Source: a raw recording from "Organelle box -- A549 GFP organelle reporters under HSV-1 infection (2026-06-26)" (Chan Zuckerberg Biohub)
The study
Live A549 human lung adenocarcinoma cells, each well carrying one GFP-tagged organelle marker, are left uninfected or infected with mCherry-tagged herpes simplex virus 1 at MOI 3 and imaged every 3 h on a spinning-disk confocal. The collection follows organelle reporters, label-free phase, DNA and virus signal together.

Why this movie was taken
It is one of 9 fields of the uninfected control (well A3) for this marker, to set beside 32 infected fields (wells B3, C3). Fields of one well may overlap and are not independent replicates. Top left: GFP-tagged SLC3A2, a plasma membrane marker, as a maximum projection that may not span the cells' whole depth. Top right: phase reconstructed from brightfield, one plane. Bottom left: the virus's mCherry, one plane; no virus was added here. Bottom right: Hoechst (DNA), one plane. There are 7 frames, from 0 to 18 h after virus was added to the infected wells; 0.352 µm per pixel. Contrast is fixed, gamma 0.7, and the brightest parts can saturate. Bleaching, drift and focus are not corrected. Cells can move, divide or detach unseen between frames. Nobody chose this field for what it shows.

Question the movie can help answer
What do the membrane marker, cell shape, cell number and nuclei do over 18 h without virus?

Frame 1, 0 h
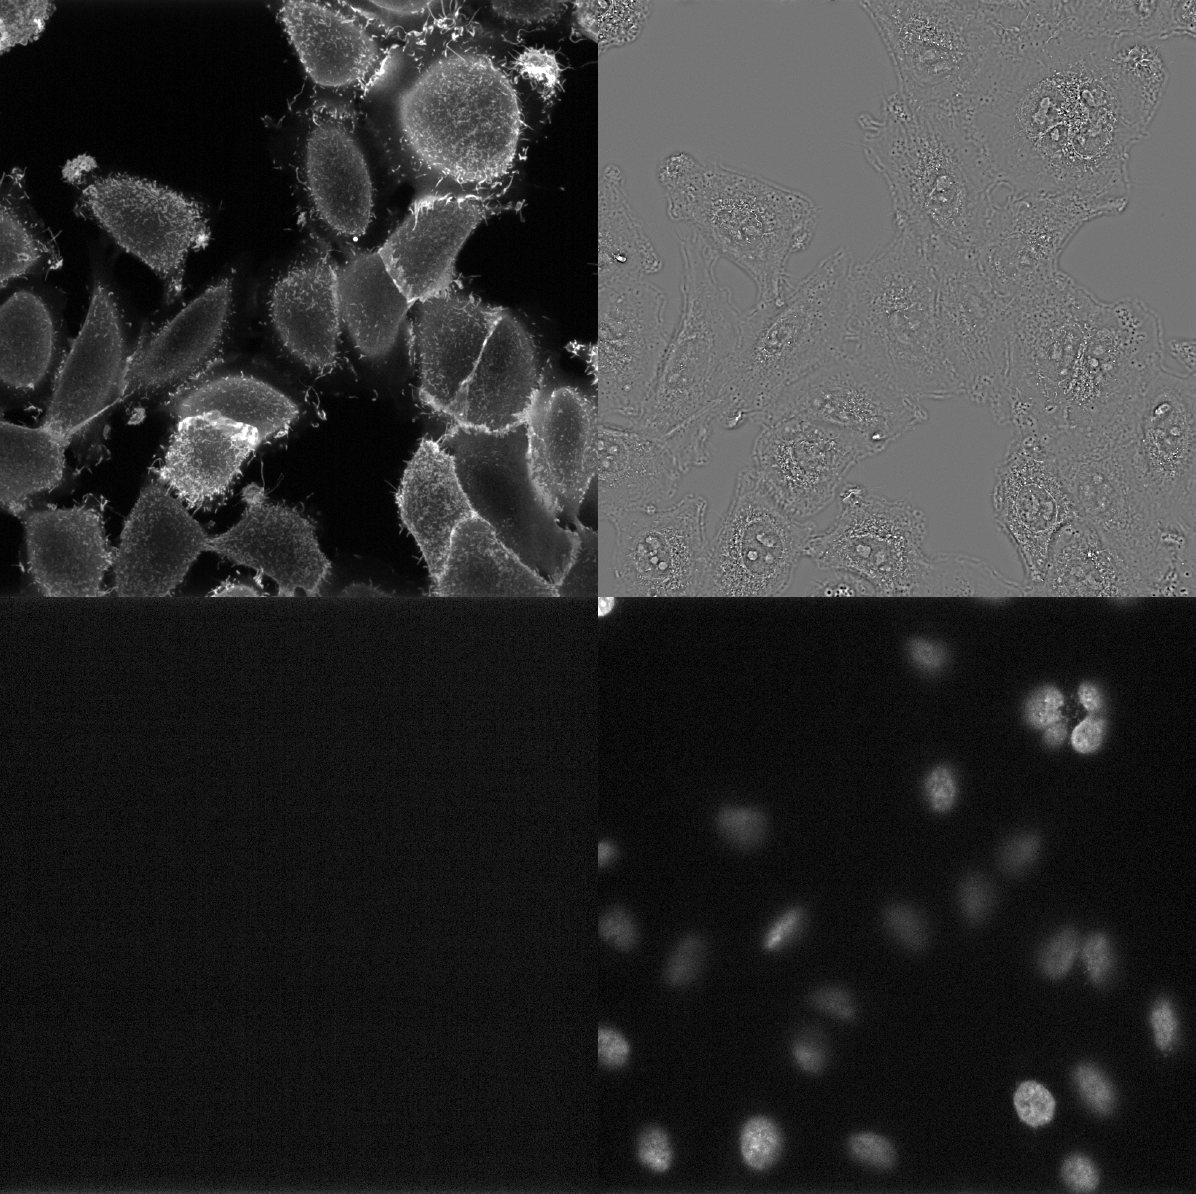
These A549 cells are an alveolar-type lung carcinoma line growing as a subconfluent, loosely connected sheet, and the GFP tag reports where SLC3A2 (CD98 heavy chain) sits. From other work, SLC3A2 pairs with light chains such as LAT1 and xCT to bring amino-acid exchangers to the surface, and it also binds β1-integrins, linking nutrient uptake to adhesion and growth (PMC10562705). Herpes simplex virus remodels membranes and rounds cells, so this uninfected well shows how much the surface, shape, number and nuclei change through ordinary growth alone.

At 0 h the cells look healthy and attached. SLC3A2 lines the surface and decorates short, microvillus-like projections, and is strongest where neighbours abut, probably because two membranes lie together there. Phase shows thin, spread margins reaching beyond the marked cell bodies, so the projection probably misses some of the low, basal membrane. About twenty whole nuclei are in view, plus half a dozen cut by the edges, mostly smooth ovals with prominent nucleoli in phase. One very large, domed cell holds several nuclear bodies, probably after failed division, a common feature of tumour lines; fine Hoechst puncta between them are probably mitochondrial DNA. Two closely spaced nuclei flanking a straight SLC3A2-rich border may be recent daughters. Cell-free gaps, about a quarter of the field, leave room to spread, and the mCherry channel is empty, as expected without virus.

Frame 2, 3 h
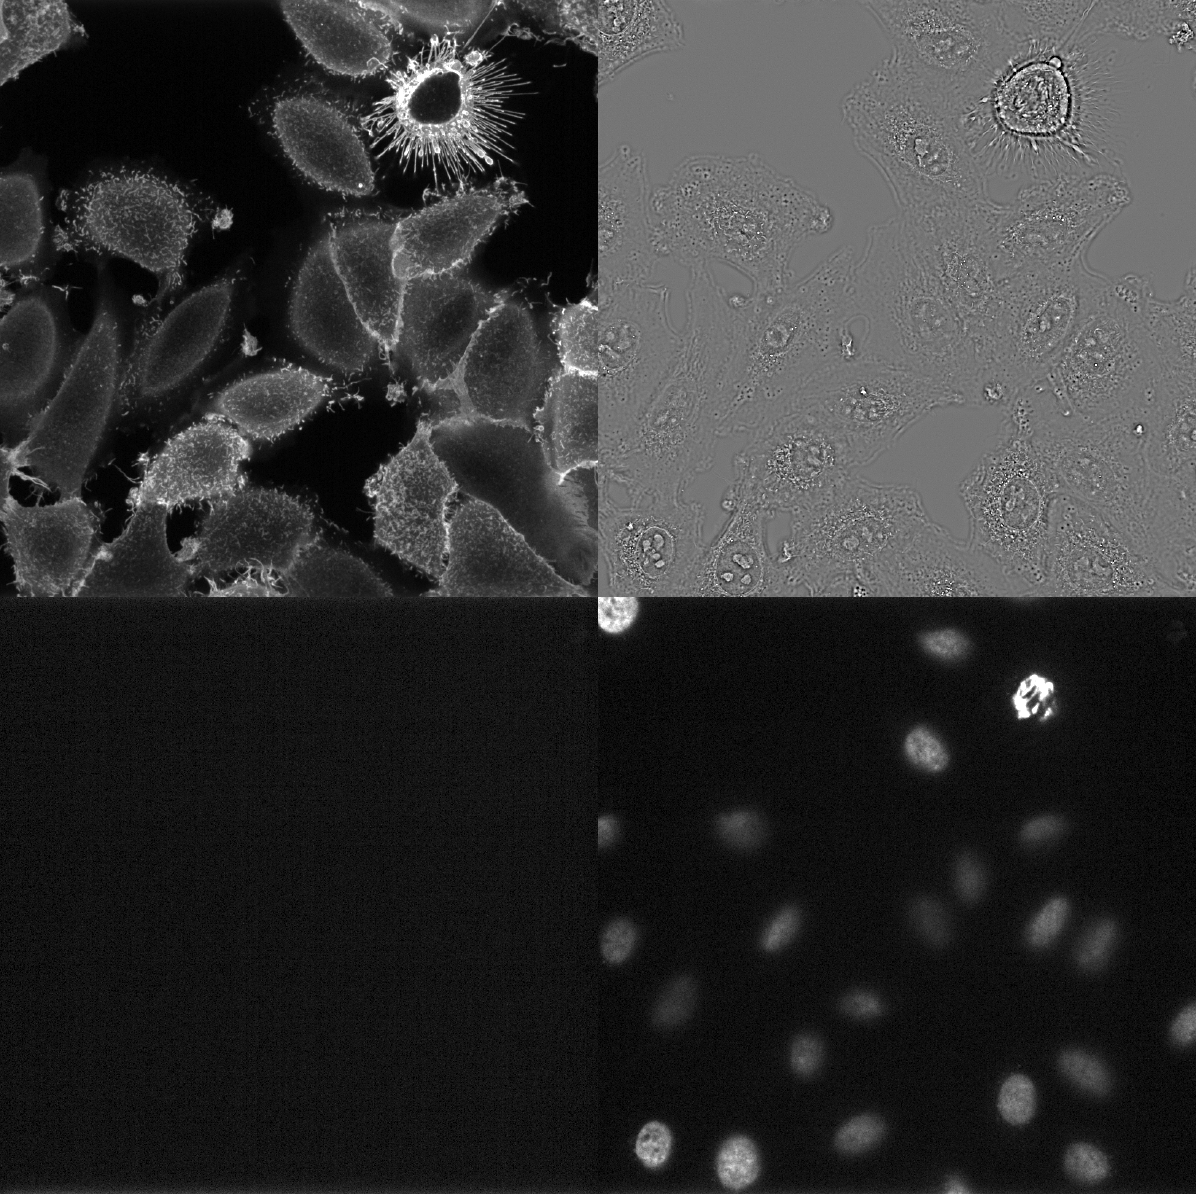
The giant multinucleated cell has probably entered mitosis. At its position, a compact rounded cell now holds a cluster of very bright, chunky chromatin in place of the separate nuclear bodies, which suggests that its nuclear envelopes have broken down and the chromosomes have condensed together. Three hours is ample for this, and the start was missed. Apoptosis could also condense chromatin, but the smooth, refractile outline and lack of extensive blebbing favour prometaphase.

As it rounded, the cell left a halo of SLC3A2-rich retraction fibres. In other cells, such fibres stay anchored by integrins and guide the spindle and later respreading (PMC7614879). The marker looks brighter probably because membrane is gathered into fibres and folds; the dark centre likely means the projection misses the cell's top.

Elsewhere cells migrate without dying: two lower cells have drawn apart, losing their SLC3A2-bright overlap. The central neighbours, already in contact at 0 h, now show longer, sharper SLC3A2-lined borders, from closer packing or a better-sampled depth. The other nuclei remain smooth ovals, and mCherry stays empty.

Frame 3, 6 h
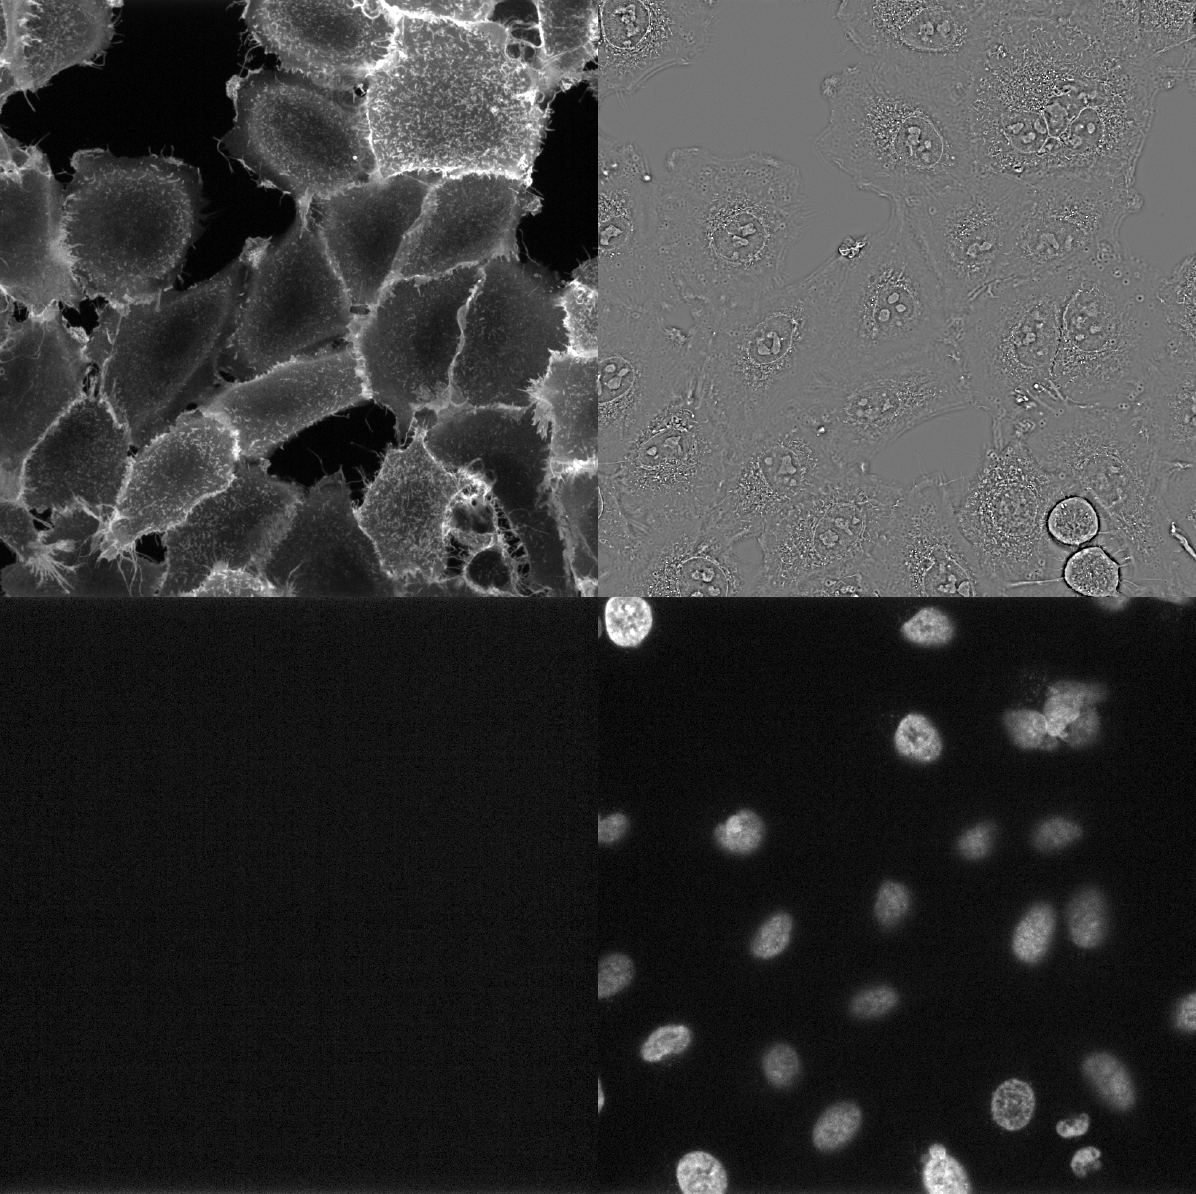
The giant cell has left mitosis without dividing. The rounded cell has respread as one broad, microvillus-covered cell, and its condensed chromatin has given way to a cluster of overlapping, decondensed nuclear lobes. Recovery rules against apoptosis. Probably many centrosomes built a multipolar spindle, or the cell slipped past the spindle checkpoint, and envelopes re-formed around scattered chromosome groups; either route preserves the multinucleated state.

At lower right, a flat interphase cell has been replaced by two round, touching cells with small, compact nuclei, almost certainly daughters of a completed division. SLC3A2-rich fibres surround them, presumably retained anchors for respreading. So one division succeeded while another failed, without virus.

SLC3A2 now outlines broader cells with more continuous contacts. Part of this is real spreading, because bare substrate in phase has fallen from just under a quarter of the field at 3 h to about a seventh. Phase already showed wide margins at 3 h, however, so the rest probably reflects a deeper-reaching projection. mCherry stays empty.

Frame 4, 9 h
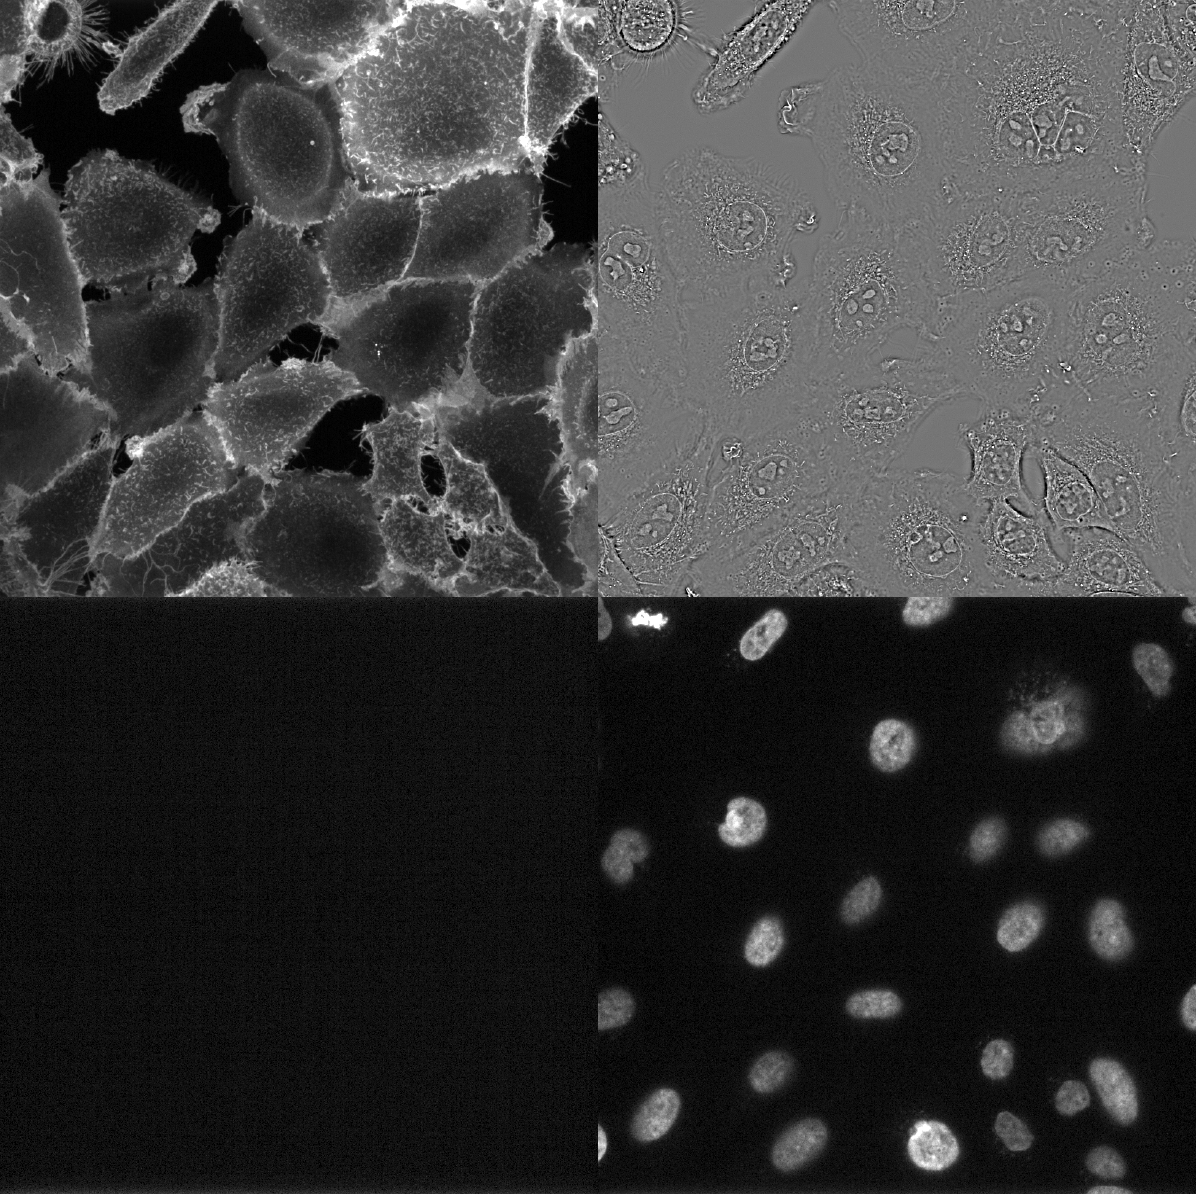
The population is proliferating: a second division has finished at lower right and a third is under way at upper left. The two rounded daughters have flattened and reattached, and the neighbour whose chromatin looked coarsely speckled at 6 h, probably prophase, has apparently divided too. Four small, SLC3A2-lined cells with small nuclei now occupy that area, beside an unchanged larger nucleus. Their membranes are still ruffled and separated by small gaps, as expected before junctions rebuild.

At upper left, a cell has rounded on radial SLC3A2-rich retraction fibres, its chromosomes gathered into a compact, intense bar, consistent with a metaphase plate. It is probably the cell whose nucleus was large and bright there at 6 h. A rod-shaped cell nearby has apparently migrated in from outside the field.

The giant cell has spread further, and its nuclear lobes remain clustered. The tiny Hoechst puncta beside them were already present at 0 h, before its mitosis, and similar puncta lie beside the nuclei of the rod-shaped cell and the small daughters, so they are more probably mitochondrial DNA than chromatin lost in the failed division. mCherry stays empty.

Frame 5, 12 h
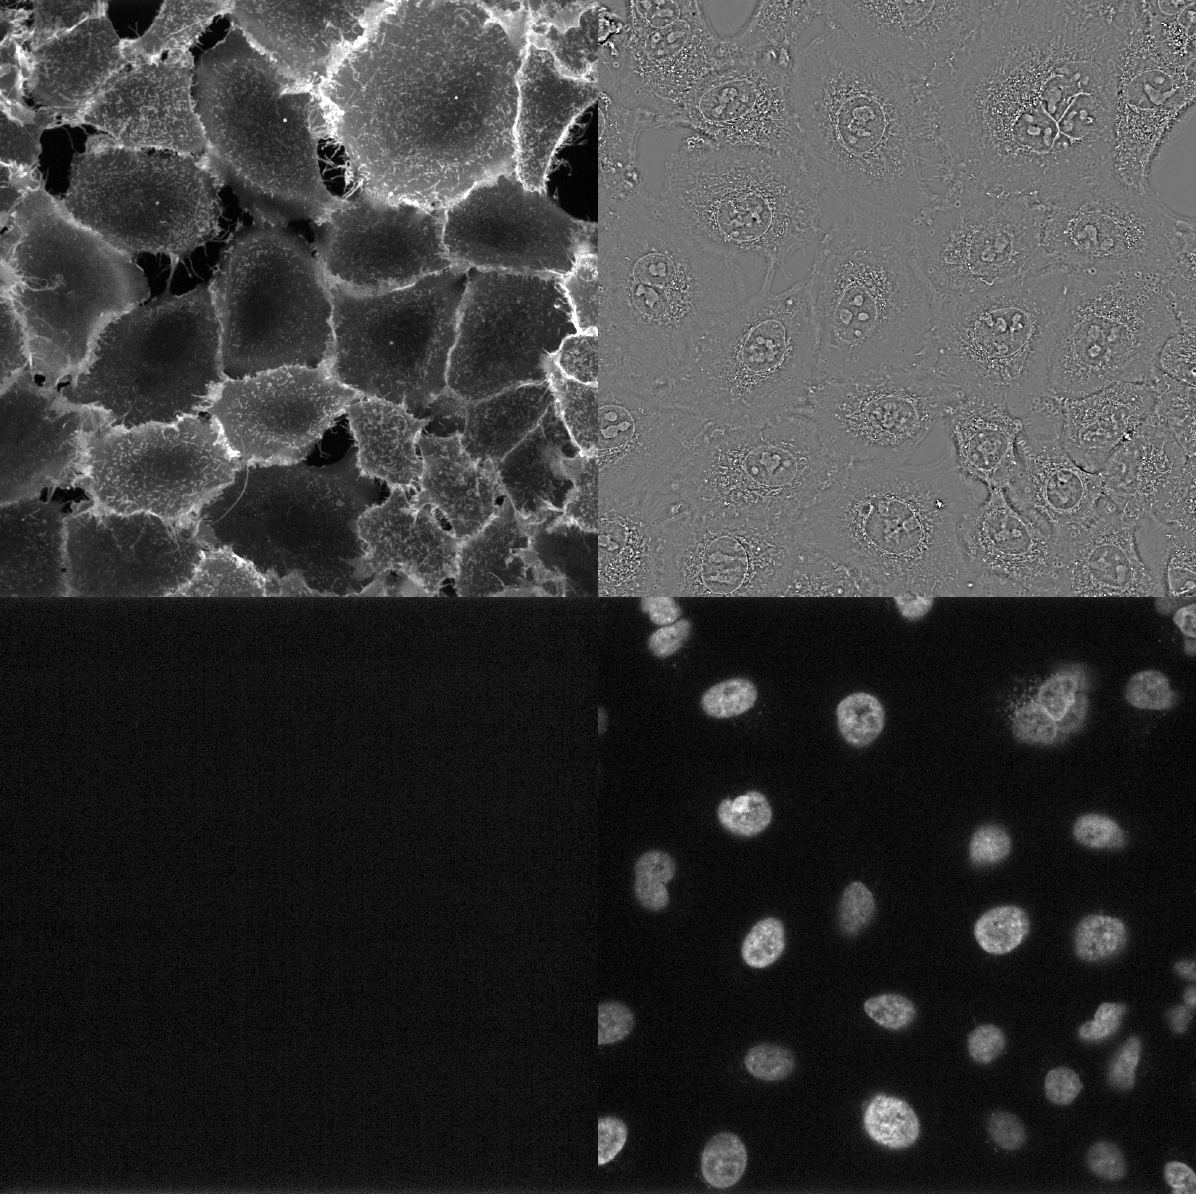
The sheet is filling its gaps through division and spreading together. The upper-left metaphase cell has apparently finished dividing: its chromatin bar is gone, and two small, adjacent nuclei lie there. At lower right, the large nucleus beside the four recent daughters has given way to two smaller, irregular nuclei in cells separated by a new SLC3A2-lined border. That cell probably divided entirely between frames. Small cells at the right edge may be another division or arrivals from outside.

The earlier daughters are flattening and closing the holes between them, while dense microvilli still cover their surfaces, probably as a reserve of folded membrane. The rod-shaped migrant has spread into the upper-left space and joined its neighbours. SLC3A2-rich fibres bridge several remaining gaps, consistent with retracting or probing edges that stay attached.

The giant cell keeps its nuclear cluster and nearby puncta, so failed division has not killed it by 12 h. mCherry stays empty.

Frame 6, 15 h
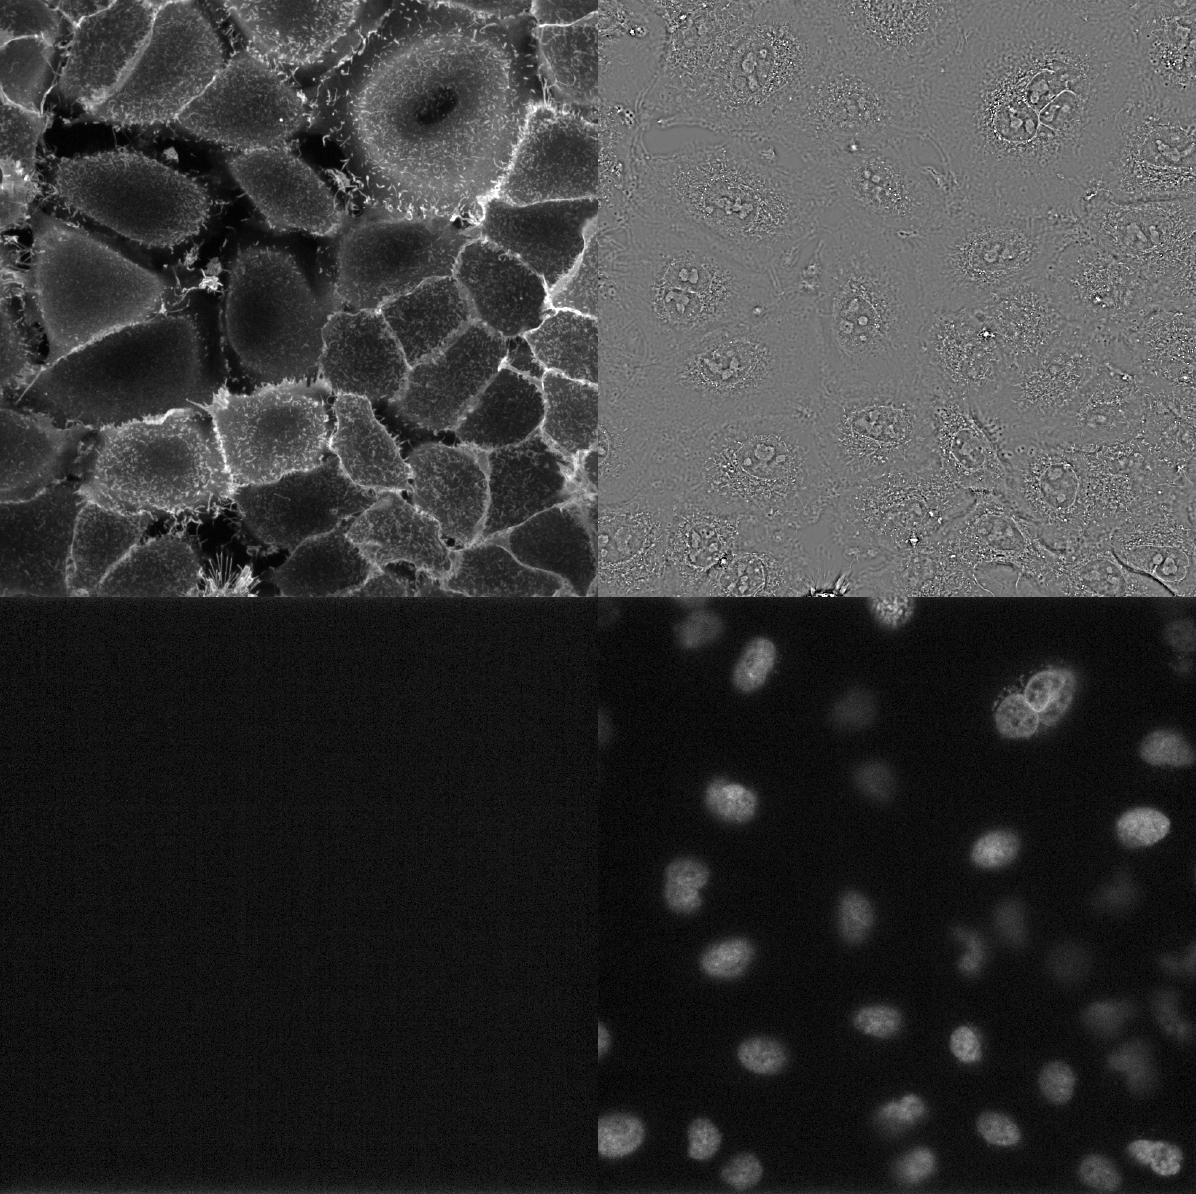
Divisions cluster in this interval: probably five cells finished mitosis since 12 h, all between frames, and another is now entering it. Two large central cells, the pair that has shared a straight border since 0 h, have given way to four small, SLC3A2-lined cells with smaller, dim nuclei. If they were sisters, their shared timing would fit a partly shared cell-cycle phase, though chance remains possible. A pair of smaller nuclei likewise replaces one larger nucleus in the elongated cell left of the giant cell and in two cells along the lower edge. At the top edge, a nucleus has condensed into bright, chunky threads while its cell is still flat, consistent with prophase. The daughters already meet along narrow borders, so respreading and junction rebuilding can take under 3 h.

Wider dark spaces now separate the left-hand cells, but phase shows only about 1% bare substrate, so the shallow projection is probably missing low margins rather than the sheet retracting. SLC3A2-rich tufts there are probably ruffles or overlapping edges rising into the sampled depth; a spiky bundle at the bottom edge probably surrounds a rounding cell, whose refractile rim phase just catches.

The giant cell persists with distinct, rounded nuclear lobes; its dark centre probably marks a dome rising beyond the projection. mCherry stays empty.

